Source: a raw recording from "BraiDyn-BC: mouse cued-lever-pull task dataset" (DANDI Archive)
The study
25 water-restricted, head-fixed mice were trained over 15 sessions to pull a lever with the right forelimb within 1 s of a tone and hold it for water. The collection links cortex-wide activity to movement and to behavioural change during learning.

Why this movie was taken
It is one excerpt of many, not chosen for its content: training day 9, female VGluT1-Cre::Ai162 mouse VG1-GC#73, awake. GCaMP6s in excitatory neurons reports population calcium, not single cells. Dorsal cortex through intact skull; olfactory bulbs at top, visual cortex at bottom, left hemisphere on left. Left panel: blue-excited fluorescence. Right: blue minus violet dF/F, brighter = more active, black -5.9% to white +41.6%, against each pixel's 25th percentile in this clip; some blood-flow signal remains on vessels. Nine raw frames averaged per frame (about 0.3 s), 0-59.4 s; no spatial scale. Missed tones: 3.9, 8.9, 13.2, 17.6, 22.0, 26.5, 31.4, 35.7, 40.2 s; tone with successful pull 53.7 s, water 54.0 s. Lever pulled 43.4-44.4, 45.1, 46.3-46.5, 50.0, 54.0-59.4 s. Licks 4.2-4.5, 17.9, 26.8, 31.7, 41.5, 43.4-44.4, 54.1-59.3 s. Load-sensor movement exceeds session average at 6-8, 18-20, 22-24, 34-38, 40-52 and 54-60 s.

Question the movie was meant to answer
How does activity across dorsal cortex relate over time to tones, movements, licking and water?

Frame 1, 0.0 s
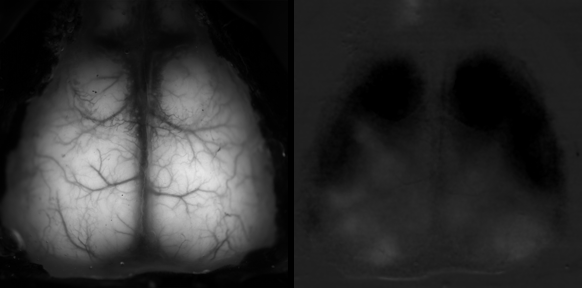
The excitatory (VGluT1) neurons of the dorsal cortex carry GCaMP6s, and the pooled fluorescence from cell bodies and neuropil, seen through intact skull, reports how strongly each region's population is driven. Firing opens voltage-gated calcium channels and calcium binds the sensor. GCaMP6s decays over roughly a second, so brief spiking is smeared in time. Frontal motor areas lie anteriorly, somatosensory cortex behind and lateral to them, retrosplenial cortex along the midline and visual areas posteriorly. Pial vessels and the midline sinus appear dark because haemoglobin absorbs light; the violet channel serves to remove most of that blood-flow signal.

In a trained mouse, a tone should recruit circuits that prepare and drive the right forelimb, mainly through left motor cortex, followed by licking and water. Here nine missed tones precede one rewarded pull, so sound, movement and reward can be partly separated.

Now, before any tone, pull or lick, the cortex is mostly quiet. Frontal cortex on both sides, with a lateral band that extends further on the right, sits below its own low baseline, while posterolateral, probably visual, cortex is slightly raised. That suggests low motor drive at rest, though the frontal dip could include inhibition, decay from earlier activity or residual haemodynamics.

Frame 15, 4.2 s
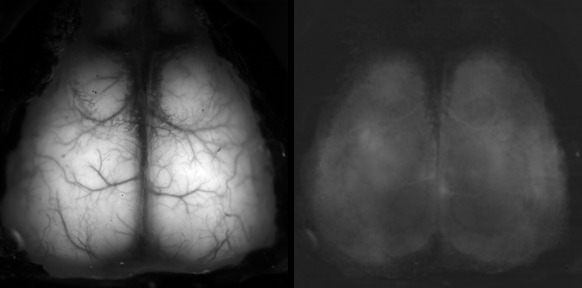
The cortex switches from patchy, spontaneous fluctuation to broad activation of both hemispheres just after the first tone (3.9 s). Before it, with no lever pull or lick recorded, frontal cortex dips, rises together with lateral patches on both sides at about 1.5 s, then dips again by 2.7 s. The frontal dip I linked to low motor drive is therefore better read as one phase of ongoing, largely bilateral fluctuation, which callosal and thalamocortical connections probably help synchronise.

Frontal and lateral populations are already climbing again by 3.6 s, before the tone, whereas the paired medial somatosensory areas switch on only after it. By 4.2 s GCaMP6s is raised across frontal and somatosensory cortex, slightly more in a left patch, probably forelimb or nearby sensorimotor cortex, and less in posteromedial, probably visual, cortex. Sound-evoked arousal and preparation to lick probably both contribute; licking is just starting, so they cannot be separated here. No pull follows, so this broad activation does not by itself indicate lever movement. Vessel-shaped signal suggests some residual blood or motion contribution.

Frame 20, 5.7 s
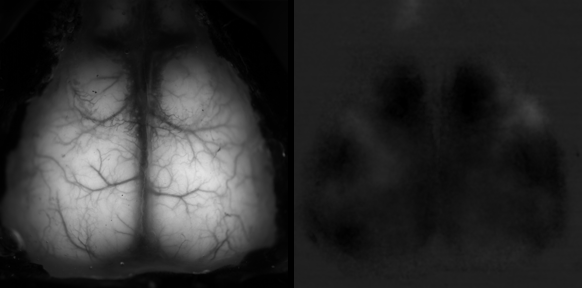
The cortex's broad response to the tone and licking breaks up within about a second, and the excitatory populations switch off in order, from the midline outward. GCaMP6s peaks near 4.5 s, with strong patches in somatosensory cortex on both sides. Medial frontal and midline cortex then drop by 4.8 s while lateral cortex stays active. That drop is fast for GCaMP6s, and the vessel-shaped midline signal fades with it, so part of the medial rise was probably blood or motion.

Activity lasts longest in an anterolateral patch, stronger on the right and still weakly raised at 5.7 s. It probably lies in or near orofacial sensorimotor cortex, where feedback from the licks that ended around 4.5 s could outlast the shared arousal. Medial frontal and lateral, probably barrel, cortex now lie below baseline, reflecting withdrawn drive, inhibition or delayed blood inflow. With no pull, nothing here indicates sustained forelimb drive. A faint rise over the left olfactory bulb from 4.8 s might reflect sniffing, but breathing was not recorded here.

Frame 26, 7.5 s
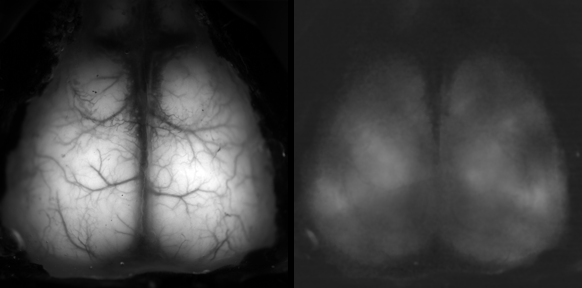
The cortex goes from its post-lick trough into a second broad, bilateral activation, this time with no tone, lick or lever pull. Above-average body movement at 6-8 s makes posture or limb movement the likeliest driver, through arousal, motor output and sensory feedback.

Medial frontal cortex first sinks further at 6.0 s, then recovers. Small posterior patches, probably visual or neighbouring association cortex, rise weakly from 6.3 s while right lateral cortex stays suppressed. Between 6.9 and 7.2 s nearly all dorsal cortex rises together, and by 7.5 s GCaMP6s is strongest in paired medial somatosensory patches, probably limb and trunk areas, and in posterolateral patches, perhaps posterior barrel or auditory cortex. This focusing fits body feedback, although movement onset is too coarsely known to say which came first.

The midline sinus now stays low, favouring neuronal calcium, but a brightening skull edge suggests some motion contribution. Broad activation therefore needs neither sound nor licking, so movement may also have contributed to the 4.2 s response.

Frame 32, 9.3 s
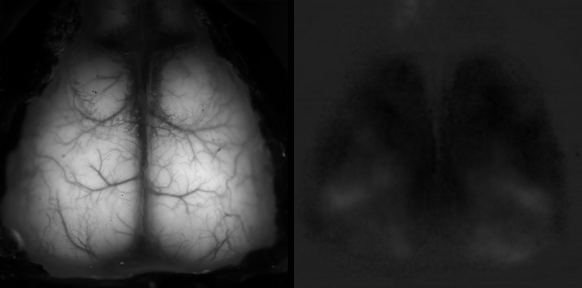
The excitatory populations peak with the movement bout and then shut down from front to back, and the second tone (8.9 s) does not reverse the decline by 9.3 s. GCaMP6s is highest at about 7.8-8.1 s in the paired medial somatosensory and posterolateral patches, while posterior, probably visual, cortex rises too and holds until about 8.4 s. Movement-related arousal or visual input could explain that later posterior phase. Frontal cortex is already falling at 8.1 s and is below baseline by 8.7 s. Motor drive probably ends while sensory areas still process feedback, though GCaMP6s decay and delayed blood inflow could deepen the trough.

By 9.3 s only posterolateral bands and weak posterior patches remain. The bands were active before the tone and keep fading, so they are not a clear sound response. With no lick or pull here, the broad response at 4.2 s now looks more dependent on licking, movement or arousal than on sound alone, although cortical state also differed. The left olfactory bulb rises again transiently, perhaps with sniffing.

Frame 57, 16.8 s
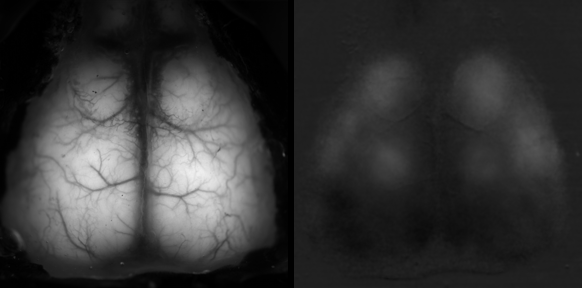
With no lick, pull or above-average body movement recorded, the cortex keeps alternating between active and quiet states, so its excitatory populations fluctuate without overt task behaviour. By 10.5 s GCaMP6s has recovered in frontal cortex, more on the right, and in a right lateral patch, while medial somatosensory and posterior areas are low. By 11.7 s the frontal-lateral pattern is nearly bilateral. It probably couples frontal motor with orofacial or barrel cortex, and whisking or facial movement that the load sensor would miss could drive it.

This pattern has largely faded by the third tone (13.2 s). A weak rise of about 2-3% spreads over frontal and somatosensory cortex at 13.5 s and is gone by 14.4 s; it is no larger than the untriggered swings around it, so a small sound response is possible but not established. Frontal-lateral activity returns by 15.6 s with raised midline, probably retrosplenial, cortex, while the paired medial somatosensory areas stay suppressed. By 16.8 s these probable limb areas have switched on, more strongly on the left, and the midline has dropped. Small limb adjustments could explain this. Such swings at rest weaken my reading of the 8.7 s frontal trough as the end of motor drive.

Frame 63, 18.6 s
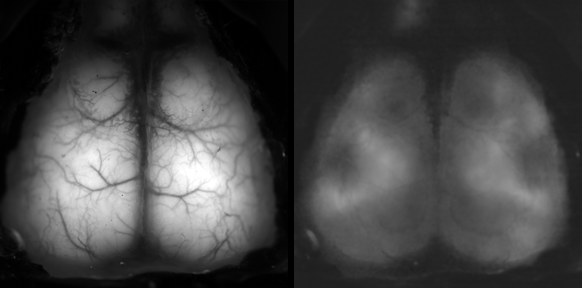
The cortex swings from its resting frontal-lateral pattern into a third broad bilateral activation, following the fourth tone (17.6 s) and a lick (17.9 s), as the movement period from 18 s begins. The limb areas that came on at 16.8 s had faded by 17.4 s, so they did not lead into this bout, and at 17.7 s most cortex is still near baseline.

By 18.0 s frontal and limb populations of both hemispheres rise together to about 10%, a little higher in the left limb area, while posterior cortex stays low. Frontal cortex then stops growing, whereas the paired medial somatosensory areas and posterolateral bands keep climbing to become the strongest by 18.6 s, when posterior, probably visual, cortex joins. A brief vessel-shaped midline signal suggests motion or blood, but it is gone by 18.3 s while cortical GCaMP6s keeps climbing. Lateral, probably barrel, cortex and medial frontal patches, active at 16.8 s, lag their neighbours, so different circuits appear engaged.

The delay fits arousal, licking and body movement prompted by the tone, with limb feedback growing as movement continues, though sound and behaviour cannot be separated here. The olfactory bulb rises again, possibly with sniffing.

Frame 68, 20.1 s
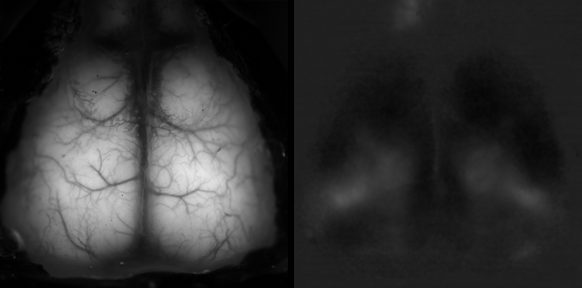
The excitatory populations peak together and then shut down from front to back late in the movement period (18-20 s), repeating the order seen after the 7.5 s bout. GCaMP6s is highest at 18.9-19.2 s in the paired medial somatosensory areas and posterolateral bands. Frontal cortex is already falling at 19.2 s, and posterior, probably visual, cortex fades from 19.5 s. By 20.1 s frontal, lateral (probably barrel) and midline cortex lie below baseline, with only the bands and weak somatosensory patches still raised.

This recurrence, with a lick this time but none before, supports a stereotyped body-movement or arousal sequence in which sensory feedback probably outlasts frontal drive. The load-sensor values are 2 s averages, so whether movement had already stopped when frontal cortex fell is unknown. The fall is quick for GCaMP6s, and a faint midline vessel signal appears at the end, so delayed blood inflow probably deepens the trough. The left olfactory bulb stays raised as cortex drops, so its drive, perhaps sniffing, is partly independent of the cortical bout.

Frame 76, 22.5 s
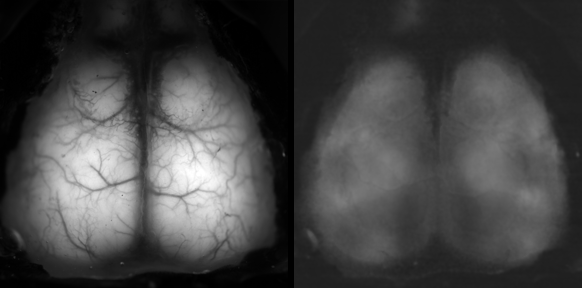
The cortex recovers from its deep trough and enters a fourth broad, bilateral activation, starting just after the fifth tone (22.0 s) within a new movement period (22-24 s), with no lick or lever pull. At 20.4 s frontal, lateral and midline, probably retrosplenial, cortex is most suppressed, while the paired medial somatosensory areas stay weakly raised. By 21.0 s activity has shifted to bilateral posterior, probably visual, patches. These give way by 21.6 s to a weak frontal-lateral pattern like that seen at rest.

By 22.2 s frontal and somatosensory populations have risen together while posterior cortex is still low; it joins by 22.5 s. This is the same order as at 18.0-18.6 s: an onset shared by frontal and limb cortex, then a posterior phase. As after the 3.9 and 17.6 s tones, the rise follows the sound within about 0.5 s, and here no lick can explain it. The tone could trigger it through arousal and body movement, though the coarse movement timing leaves their order open. Vessel-shaped midline signal at 22.2 s fades as GCaMP6s climbs, so motion or blood probably contributes mainly at onset. The left olfactory bulb rises again, perhaps with sniffing.

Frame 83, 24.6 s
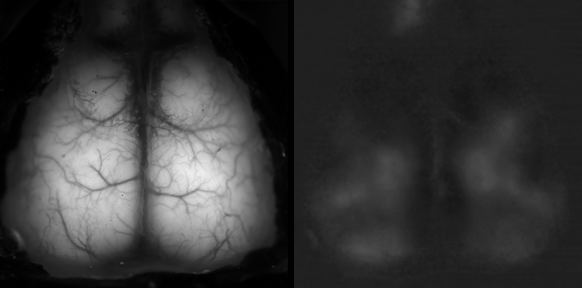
The excitatory populations narrow from shared activation to limb and posterior sensory areas, then shut down as the 22-24 s movement period ends. Frontal GCaMP6s is high at 22.8 s, falls from 23.1 s and is below baseline by 24.0 s, whereas the paired medial somatosensory areas peak around 23.4 s. Left posterior, probably visual, cortex is still strong at 24.0 s. This third front-to-back shutdown supports a recurring late sensory phase, probably from body feedback or arousal.

On the right, activity extends from the medial patch into an anterolateral arm, probably from hindlimb toward forelimb cortex. Adjacent lateral, probably barrel, cortex turns off, so drive appears selective, perhaps sharpened by inhibition. The right-sided bias and lack of a pull do not suggest lever-forelimb drive.

Between 24.0 and 24.6 s most of this signal collapses, and paramedian, probably retrosplenial, cortex sinks below baseline. GCaMP6s decay alone is probably too slow, so blood inflow may add to withdrawn drive. The left olfactory bulb stays active, again partly independent of cortex.

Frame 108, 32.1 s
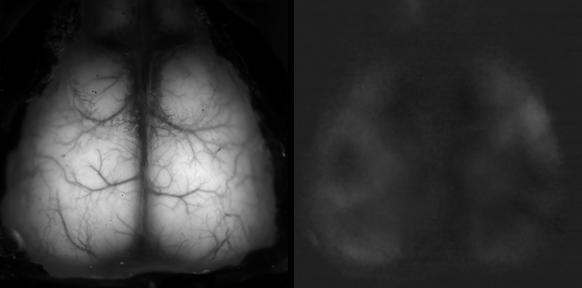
The cortex passes through its resting frontal-lateral pattern (25.8 s) and by 27.0 s shows a fifth broad, bilateral activation, after the sixth tone (26.5 s) and a lick (26.8 s). No above-average body movement is recorded here, so such movement is not required, as I had leaned toward; tone- or lick-linked arousal could suffice. The bright midline vessel signal again suggests some motion or blood contribution. As the rest fades at 27.3-27.6 s, right anterolateral cortex stays active, and a left posterior patch lasts longer still.

By 28.2 s nearly all dorsal cortex is below baseline. Blue-excited fluorescence dips as far as the corrected signal, so withdrawn drive explains this trough better than blood inflow. Frontal-lateral populations recover by 28.8-29.7 s while the paired probable limb areas stay suppressed, then give way to weak posterior patches.

After the next tone (31.4 s) and lick (31.7 s), both hemispheres activate broadly again at 31.8 s, but weakly and for only about 0.3 s. Medial areas drop first, leaving a right anterolateral patch as the strongest site at 32.1 s. The same residue follows licking at 5.4-5.7 and 27.6 s, which supports orofacial drive. Tone plus lick therefore recruits a similar sequence each time, with an amplitude that varies, perhaps with prior state.

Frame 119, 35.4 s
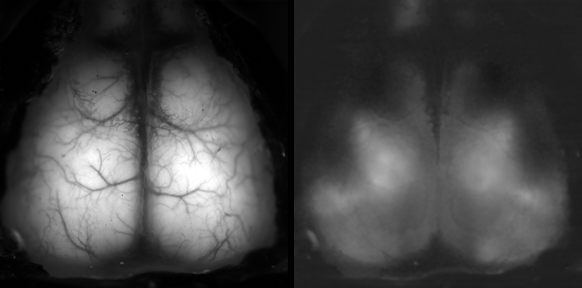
The excitatory populations build another bilateral activation in two steps before the next tone (35.7 s), without a lick or pull. At 32.7 s, after the brief activation at 31.8 s, GCaMP6s is low again, lowest in the paired probable limb areas and posterior cortex; a trough after even this small activation fits a rebound, though ongoing fluctuation is also possible.

Weak midline, probably retrosplenial, and posterior activity gives way by 34.2 s to medial frontal, lateral and posterolateral patches, with the limb areas still suppressed. At 34.5 s frontal and probable barrel cortex fire a short burst on both sides, about 17% and 13%, the strongest frontal activity so far, and it has more than halved by 34.8 s. The limb areas then take over, and by 35.4 s they dominate at 20-25%, with anterolateral arms probably reaching forelimb cortex, while lateral frontal and probable barrel cortex have switched off.

A short whisking or facial movement, or a motor command, followed by limb feedback could produce this exchange; movement from 34 s makes body feedback and arousal likely drivers of its second step. The dark midline sinus favours neuronal calcium, despite slight skull-edge brightening. The left olfactory bulb rises again.

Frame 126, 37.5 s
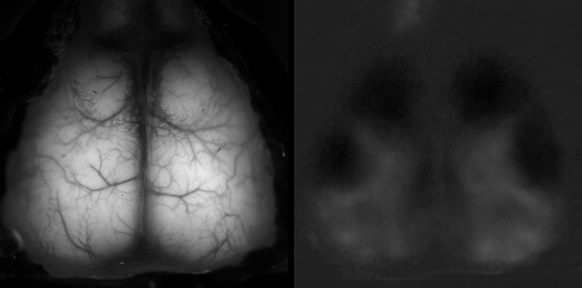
The limb populations hold this activation for about 2 s, longer than in earlier bouts, then switch off within the movement period (34-38 s). GCaMP6s in the paired probable limb areas strengthens by 35.7-36.0 s, more on the left, and evens out by 36.6 s. The left bias begins by the tone (35.7 s) and no pull follows, so it does not establish a lever command; small right-limb movements could explain it.

Lateral frontal cortex, depressed at 35.7 s, partly recovers by 36.0-36.6 s, as do edges of probable barrel cortex. Tone-linked arousal or renewed movement could supply this brief second drive. Posterior, probably visual, cortex strengthens by 36.6 s and outlasts the frontal recovery, repeating the late posterior phase.

Between 36.9 and 37.5 s the limb signal collapses, paramedian, probably retrosplenial, cortex sinks, and frontal and barrel areas become deeply suppressed. Withdrawn drive plus blood inflow again fits. The load-sensor values are 2 s averages, so movement may have ended by then and the collapse could simply follow it. The left olfactory bulb begins fading last.

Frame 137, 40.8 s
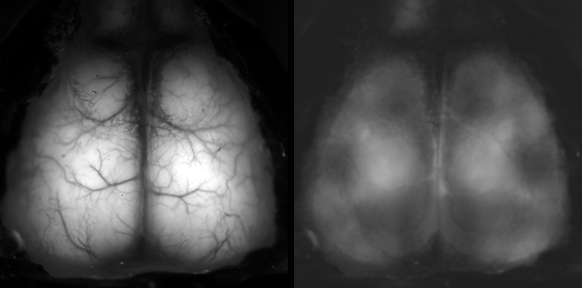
The cortex finishes shutting down, passes through its resting frontal-lateral state, then enters another bilateral activation with the tone (40.2 s) and the movement period from 40 s. At 38.1 s nearly all areas are low, most deeply lateral frontal and probable barrel cortex. These recover first: by 38.7 s medial frontal and lateral patches are active on both sides, while paramedian, probably retrosplenial, cortex stays suppressed, and a stronger right-sided link at 39.0 s fades by 39.6 s.

GCaMP6s is raised across both hemispheres by 40.2 s, and by 40.8 s the paired probable limb areas dominate, with posterior, medial frontal and probable barrel cortex lagging. Raw fluorescence brightens there too, favouring real calcium entry, although strong midline vessel and skull-edge signals suggest added motion or blood. Because the next lick comes at 41.5 s and no pull follows immediately, body movement and tone-linked arousal are likelier drivers. The left olfactory bulb, quiet during the trough, rises again.

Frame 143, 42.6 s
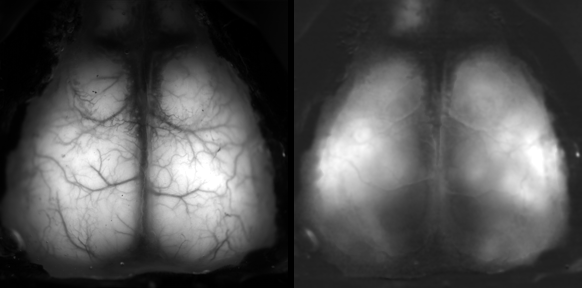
The cortex hands activity from the paired probable limb areas to lateral somatosensory cortex instead of repeating its front-to-back shutdown. At 41.1 s the limb areas are strong while probable barrel cortex is still low on both sides. The limb areas peak at about 41.4 s, around the lick (41.5 s), as barrel and frontal populations switch on, and by 42.6 s GCaMP6s is strongest across probable barrel and orofacial cortex, near 40% on both sides. Medial limb cortex fades only partly, to about 25%, and paramedian, probably retrosplenial, and medial visual cortex sink.

Lateral drive keeps growing for about 1 s after that lick with no further lick recorded, so feedback from a single lick is an unlikely full explanation. Whisking or facial movement within the ongoing movement period probably adds input, and frontal cortex's continued rise suggests renewed motor drive or arousal. The next pull and licks come at 43.4 s, so preparation is possible, but the bilateral pattern is not specific to the right forelimb. Vessel outlines along the midline suggest blood inflow contributes to the medial decline. The left olfactory bulb strengthens too, consistent with sniffing.

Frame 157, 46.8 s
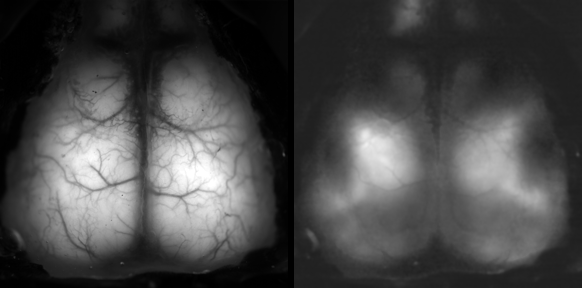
The cortex shifts from frontal-lateral to limb-centred activation as the mouse makes three untriggered pulls. GCaMP6s in probable barrel and orofacial cortex climbs to the top of the display range at 42.9-43.2 s, when paired frontal patches, probably motor cortex, reach about 30%. The pull and licks begin at 43.4 s, so this fits preparation, though averaging could include their onset and whisking could contribute.

By 44.1 s, with pulling and licking still under way, the lateral and frontal signals have fallen by about half, while the paired limb areas, which never switched off, have risen again to about 35%. Orofacial drive therefore does not simply follow licking. The limb areas stay active through the pulls at 45.1 and 46.3 s, probably from movement feedback, while frontal and barrel cortex fade to weak activity, still above baseline, by 46.2 s. The left anterolateral arm, probably forelimb cortex, rises from 24 to 34% between 46.2 and 46.8 s while its right counterpart does not, fitting right-forelimb use in the third pull, but similar bias occurred without pulls. Midline vessel signal flares around the pulls at 43.5-44.1 and 45.3 s, suggesting motion or blood, while the limb signal persists. The left olfactory bulb remains active.

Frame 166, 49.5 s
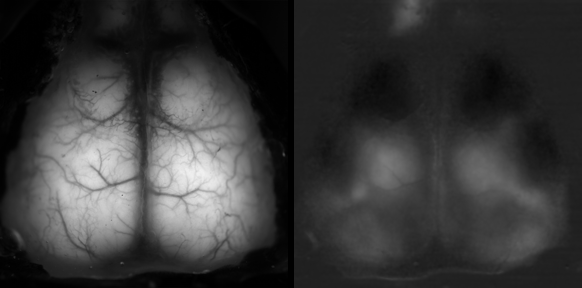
The limb-centred state gives way to a brief cortex-wide drive and then a front-to-back shutdown, with no pull or lick between 46.5 and 50.0 s. By 47.4 s frontal and probable barrel cortex rejoin on both sides. The anterolateral edge of the left limb patch, probably forelimb cortex, fades by 47.7 s while the medial part, probably hindlimb and trunk, persists and evens out with the right. That selective loss about 1 s after the pull fits fading right-forelimb feedback, strengthening the case for pull-related activity at 46.8 s.

Posterior, probably visual, cortex is still strong at 48.0 s as frontal cortex falls, and by 48.6 s frontal GCaMP6s is below baseline. The limb areas decline more slowly through 49.5 s, probably sustained by feedback from ongoing above-average movement. Faint midline vessel signal suggests blood inflow deepens the trough. Frontal cortex is deeply suppressed only 0.5 s before the next pull, so the preparatory-looking rise at 43.2 s is not a general prelude to pulling. The left olfactory bulb stays active.

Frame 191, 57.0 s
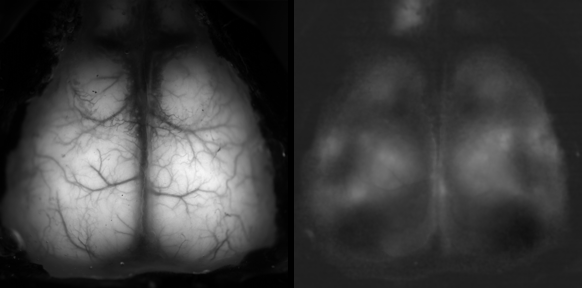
The successful trial recruits cortex from near baseline and then holds a limb and orofacial state through lever hold, licking and water. The untriggered pull at 50.0 s looks different. At 50.1 s the paired limb areas rebound from about 14 to 22% on both sides alike, posterolateral and posterior cortex rise with them and midline vessel signal flares, while frontal and probable barrel cortex barely lift. By 50.7 s these are suppressed again as the limb areas decline; by 51.9 s the limb signal has collapsed, and at 53.4 s, just before the tone, only weak activity remains.

By 54.6 s GCaMP6s is high across frontal, limb and lateral cortex on both sides. Tone, pull, water and licking fall within 0.4 s, so their contributions cannot be separated. Strong midline vessel signal suggests added motion or blood; it is weaker but still present at 57.0 s, when limb and probable orofacial patches persist, probably through feedback from licking and holding. Left cortex does not dominate, so no lever-specific command is resolved. Posterolateral, probably visual, cortex hardly joins and slips just below baseline by 57.0 s, so the posterior phase I called recurring is not obligatory. Blue-excited fluorescence there stays slightly raised, so that dip partly depends on blood correction. The left olfactory bulb, weak at 51.9-53.4 s, is active again, perhaps with sniffing.

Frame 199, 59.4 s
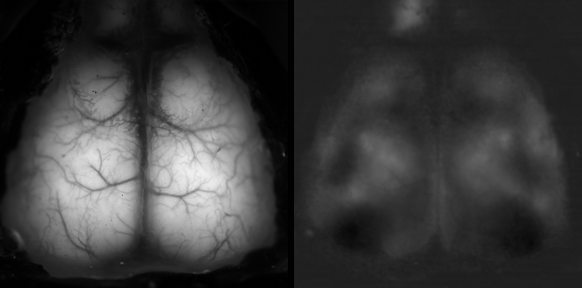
The cortex keeps its limb and orofacial populations engaged while the mouse holds the lever and licks; activity drops a little further by 57.6 s and then holds a low plateau instead of collapsing. GCaMP6s in the paired probable limb areas falls from about 16 to 12% and stays at 11-14%, with the right lateral strip also raised, through 59.4 s, about 5 s after the pull. Since the sensor decays over roughly a second, input must be continuing, probably feedback from licking, holding and posture. The step down could reflect adaptation or waning arousal as water is consumed. The right limb patch fades somewhat more, but the left bias is too small to indicate a right-forelimb hold signal.

Posterolateral, probably visual, cortex stays a few percent below baseline after correction, easing briefly at 58.5 s, so drive remains selective rather than cortex-wide; its blue-excited fluorescence is not below baseline, so active inhibition is not shown. The midline vessel signal weakens further while limb activity persists. The left olfactory bulb stays active.

Across the clip, every tone that arrives while the cortex is quiet is followed by some rise within about 0.9 s, usually with a lick or movement, but similar activations also occur without tones, and one rewarded trial cannot isolate water.

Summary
Excitatory cortical neurons signal population drive through GCaMP6s. Here they alternate between a frontal-lateral pattern, common during quiet rest (16.8 s), and broad bilateral activations centred on paired probable limb areas. These activations come near tones, licks or body movement (4.2, 7.5, 18.6, 22.5, 27.0, 35.4, 40.8 s, and weakly at 31.8 s). Several begin with frontal and limb cortex together and end front to back, with limb and posterior, probably visual, cortex outlasting frontal cortex (24.6 s); quick collapses probably combine withdrawn drive with blood inflow. A frontal-barrel burst precedes limb activation at 34.5-35.4 s. Activity spreads to probable barrel and orofacial cortex by 42.6 s, then returns to limb areas by 44.1 s during untriggered pulling. After the rewarded pull (54.0 s), broad activation narrows to limb and orofacial patches that weaken until 57.6 s and then hold a low plateau to 59.4 s. Callosal and thalamocortical pathways probably synchronise the hemispheres, while arousal and sensory feedback probably shape each pattern.

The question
The movie answers partly. Tones matter when the cortex is quiet: all eight such tones are followed within about 0.9 s by a rise in mean cortical signal, six of them by more than 4%, which only about a quarter of quiet moments show by chance. The two others (8.9, 35.7 s) fall inside activations already under way, and the responses at 13.2 and 31.4 s are small. Five tones are followed by licks within about 0.4 s, and several by movement, so sound may act mainly through the behaviour and arousal it evokes; in other mice, small sound-evoked body movements predict sound responses in visual cortex (PMC9905016). In a clip from another mouse, with 11 missed tones and little licking, activation after quiet-state tones was not above chance. Tones are not required either: 7.5 and 35.4 s precede the next tone. Movement often accompanies limb-centred activity, but 27.0 s lacks above-average movement, and 2 s movement averages cannot time onsets or ends. Right anterolateral activity outlasts licking at 5.7, 27.6 and 32.1 s, yet lateral activity halves during licking at 44.1 s. The 50.0 s pull comes with a brief bilateral limb and posterior rise; pulls show no reliable left dominance (46.8 versus 50.1 s). Activity persists from 54.6 to 59.4 s, but tone, pull, licking and water overlap, so water's effect is unresolved. One session cannot show learning.

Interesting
1. The left olfactory bulb activates more visibly than the right, trails mean cortical activity by about 0.3-0.6 s and often outlasts it (24.6, 59.4 s). Sniff-linked input could drive it. I am confident of the timing but unsure about the asymmetry, which could reflect airflow, expression or optical access; both bulbs brighten in a day 12 clip of this mouse, so it is not fixed. Recording respiration while blocking each nostril in turn would test this.

2. The balance between frontal-lateral and limb populations can shift within about 1 s (34.5-35.4, 41.4-42.6 and 43.2-44.1 s). Frontal and barrel cortex rise and fall together, while limb cortex follows them less closely. Switching between whisker or facial and limb behaviour, or competition between networks, could explain this. The shift is clear; its cause is uncertain. Face, whisker and paw video, followed by local optogenetic silencing, would separate these.

3. Posterolateral, probably visual, cortex hardly joins the rewarded activation and lies slightly below baseline from 57.0 s, although it joined several earlier bouts. Reward engagement may withdraw visual drive. Confidence is low from one trial: its blue-excited fluorescence stays slightly raised, so the dip depends on blood correction, and in a day 12 rewarded hold of this mouse it was brief and mainly left-sided. Many rewarded trials, uncued water, retinotopic mapping and improved haemodynamic correction would test this.

